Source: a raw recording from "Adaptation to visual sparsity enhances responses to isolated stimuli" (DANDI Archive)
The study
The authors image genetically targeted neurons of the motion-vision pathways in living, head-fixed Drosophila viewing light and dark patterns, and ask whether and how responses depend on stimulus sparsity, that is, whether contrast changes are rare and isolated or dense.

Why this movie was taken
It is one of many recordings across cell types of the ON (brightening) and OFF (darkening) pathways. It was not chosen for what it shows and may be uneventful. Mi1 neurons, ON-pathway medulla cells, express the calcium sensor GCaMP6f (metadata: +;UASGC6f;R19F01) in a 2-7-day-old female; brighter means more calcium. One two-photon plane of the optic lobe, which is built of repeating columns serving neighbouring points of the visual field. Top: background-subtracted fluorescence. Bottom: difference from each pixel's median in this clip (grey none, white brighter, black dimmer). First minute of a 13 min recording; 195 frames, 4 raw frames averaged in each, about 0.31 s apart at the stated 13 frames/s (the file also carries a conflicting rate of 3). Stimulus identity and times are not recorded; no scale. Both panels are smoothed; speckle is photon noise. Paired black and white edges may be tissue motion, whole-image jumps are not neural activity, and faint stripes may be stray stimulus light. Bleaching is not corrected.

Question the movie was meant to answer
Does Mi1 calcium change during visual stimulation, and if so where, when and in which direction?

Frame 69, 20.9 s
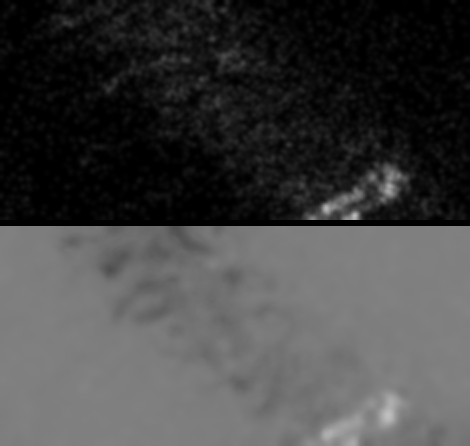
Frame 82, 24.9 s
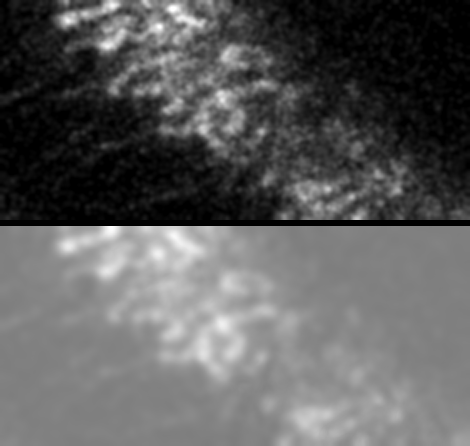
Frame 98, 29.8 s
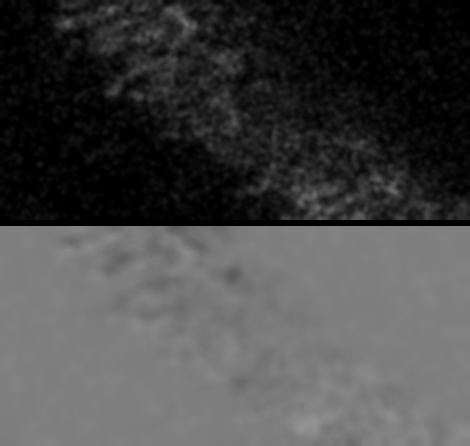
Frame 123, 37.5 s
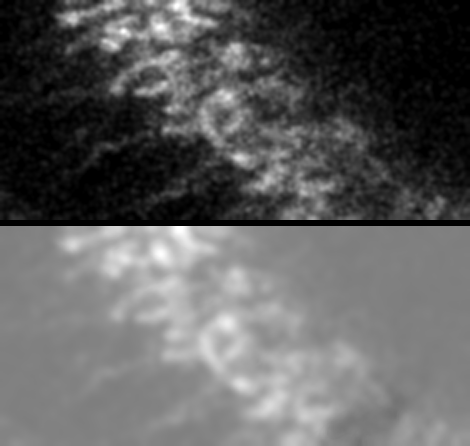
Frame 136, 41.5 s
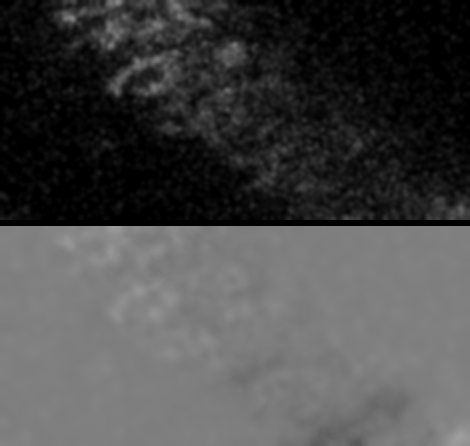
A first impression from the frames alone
The lone column's three-second activation does not recur before the apparent repeat of the episode that followed it. Frames: the strip loads alone from about 19.7 s and stays high through 23.7 s, just before the array-wide episode at 24-29 s. A similar episode, with late joining, sag, far-end-first second peak and clearance, returns about 28.6 s later. The matching window before it, about 48.3-52.3 s, shows this strip falling below its median and staying there (49.2, 51.1 and 52.6 s). Inference: if the later episode repeats the same stimulus, the lone activation is not locked to it. That favours spontaneous depolarisation or a prolonged up-state in one Mi1 cell or a few neighbours, or a cause in the preceding stimulus. GCaMP6f decay alone should not hold the signal for three seconds, so calcium was probably still entering. Stimulus order is unrecorded, so a different preceding stimulus remains possible.

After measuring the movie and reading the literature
One visual column lights up alone for seconds
Once in one minute, in one fly, a narrow column of brightness-sensing (Mi1) cells became as active as during a full response for about four seconds while most other columns stayed near rest; whether the cell did this by itself or saw something is not known.

Whether this event is spontaneous was not tested: there is no stimulus log, no dark recording and only the first minute of 13. What follows is one event in one fly.

Mi1 cells tile the medulla, roughly one per column, and should brighten when light increases at their point in space. Here the whole band responds to seven events two seconds apart and then to four longer episodes. Between the train and the first long episode, one strip near the lower end rises alone.

The event is real. It climbs over about two seconds from 18.8 s and holds 407 ± 11 raw units from 20.9 to 23.7 s, matching its earlier peaks (389-435), while the rest of the band is mostly at 43-75. Motion, saturation and averaging do not explain it. The strip's signals otherwise decay within about a second, so calcium was probably still entering. In a census of 48 tiles and six between-episode windows, only two tiles, both on the strip, stayed high alone for 2.5 s, in one window. Before the later, similar episode the strip is at 31, equal to its neighbours. The observation stands.

The inference drawn from it is weaker. L5 and Tm1 movies from other flies share the timetable. Tm1 fires a second burst after the fourth sweep but not after the first, and L5 has a larger hump before the fourth; sweep order suggests four directions. The 'repeat' is probably a different stimulus, so a missing lone event before it does not test locking.

Evidence for a non-visual origin: the ramp and plateau differ from flash responses; the same strip was in weaker excess when the clip opened (r = 0.89); another column rose alone at 2.8 s; L5 and Tm1 are silent at 19.7-23.7 s; and the next episode begins at the far end, so its front did not enter at the strip.

Evidence against: columns far from the strip and close to it creep upward before the episode, which they do not do before the fourth. The early excess falls when L5 and Tm1 were also partly active, so it may be light-driven. Other flies have other receptive fields. Higher troughs between flashes fit an after-effect in an excitable column.

I favour a spontaneous state at about 50%. Ten searches found no report of such Mi1 events, but the source paper could not be opened; the nearest opened work shows light-driven Mi1 plateaus (PMC13211874). The deciding test is alignment of all 13 minutes to the stimulus log, with recordings in darkness.

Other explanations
1. A small local stimulus in this column's receptive field (about 25%). For: other columns rise before the episode; receptive fields differ between flies. Against: L5 and Tm1 silent; a travelling front entering at the strip does not fit, since the next episode begins at the far end.
2. After-effect of the flash train in an excitable or poorly adapting column (about 18%). For: higher troughs between flashes (120-170 vs 92-120), lone pattern partly present in a trough (r = 0.63), excess gone after about 30 s. Against: bright before the flashes too; it fell to 96 before rising.
3. Motion, focus, saturation, averaging or display (about 3%). Four-frame averaging and light smoothing blur time by about 0.3 s and space by a few pixels but cannot make a fixed column-shaped plateau over some 13 frames. Per-frame background subtraction is uniform. The one-minute excerpt does limit the count and makes 'does not recur' a statement about one minute. The strip is cut by the lower frame edge, so its full extent is unseen.
4. Unhealthy cell (about 4%, hard to exclude). Against: normal flash and sweep responses and normal later baseline.

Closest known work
- PMC13211874 (nearest; opened at matched passages): GCaMP6f in Mi1 gives a transient then a sustained plateau to full-field light, back to baseline at light offset, sharpened by C2 feedback. Same: cell type, sensor, plateau in Mi1. Different: light-driven, full-field. Left as new: a plateau in one column while most others are near rest.
- PMC7485980 (matched passages): serotonin raises basal calcium in L2 terminals. Different: L2, drug-evoked, not one column.
- PMC9884108 (matched passages): regionally isolated spontaneous activity in antennal-lobe interneurons. Different: olfactory, compartments within a cell.
- PMC6079023 (matched passages): Mi1 calcium under L1 optogenetics; no spontaneous Mi1 events in the passages returned.
- PMC8371135: no match for 'spontaneous' or 'baseline activity'.
- PMC3012687 (not opened; search entry only): intrinsic activity in the fly brain gating visual information, from multiunit and field potentials.

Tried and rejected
- Motion as the cause: rejected.
- Slow sensor decay as the cause: rejected.
- 'Below median' as active suppression: rejected, equal to neighbours.
- Fourth episode as a clean repeat of the first: not accepted.
- A repeated single-column phenomenon in this clip: not supported by the stricter census, which keeps one sustained event. The looser detector also kept only brief ones, and its counts in other movies were not used as rates because they include moving spots and sweep edges.
- The first registration attempt failed on a software argument and was rerun.

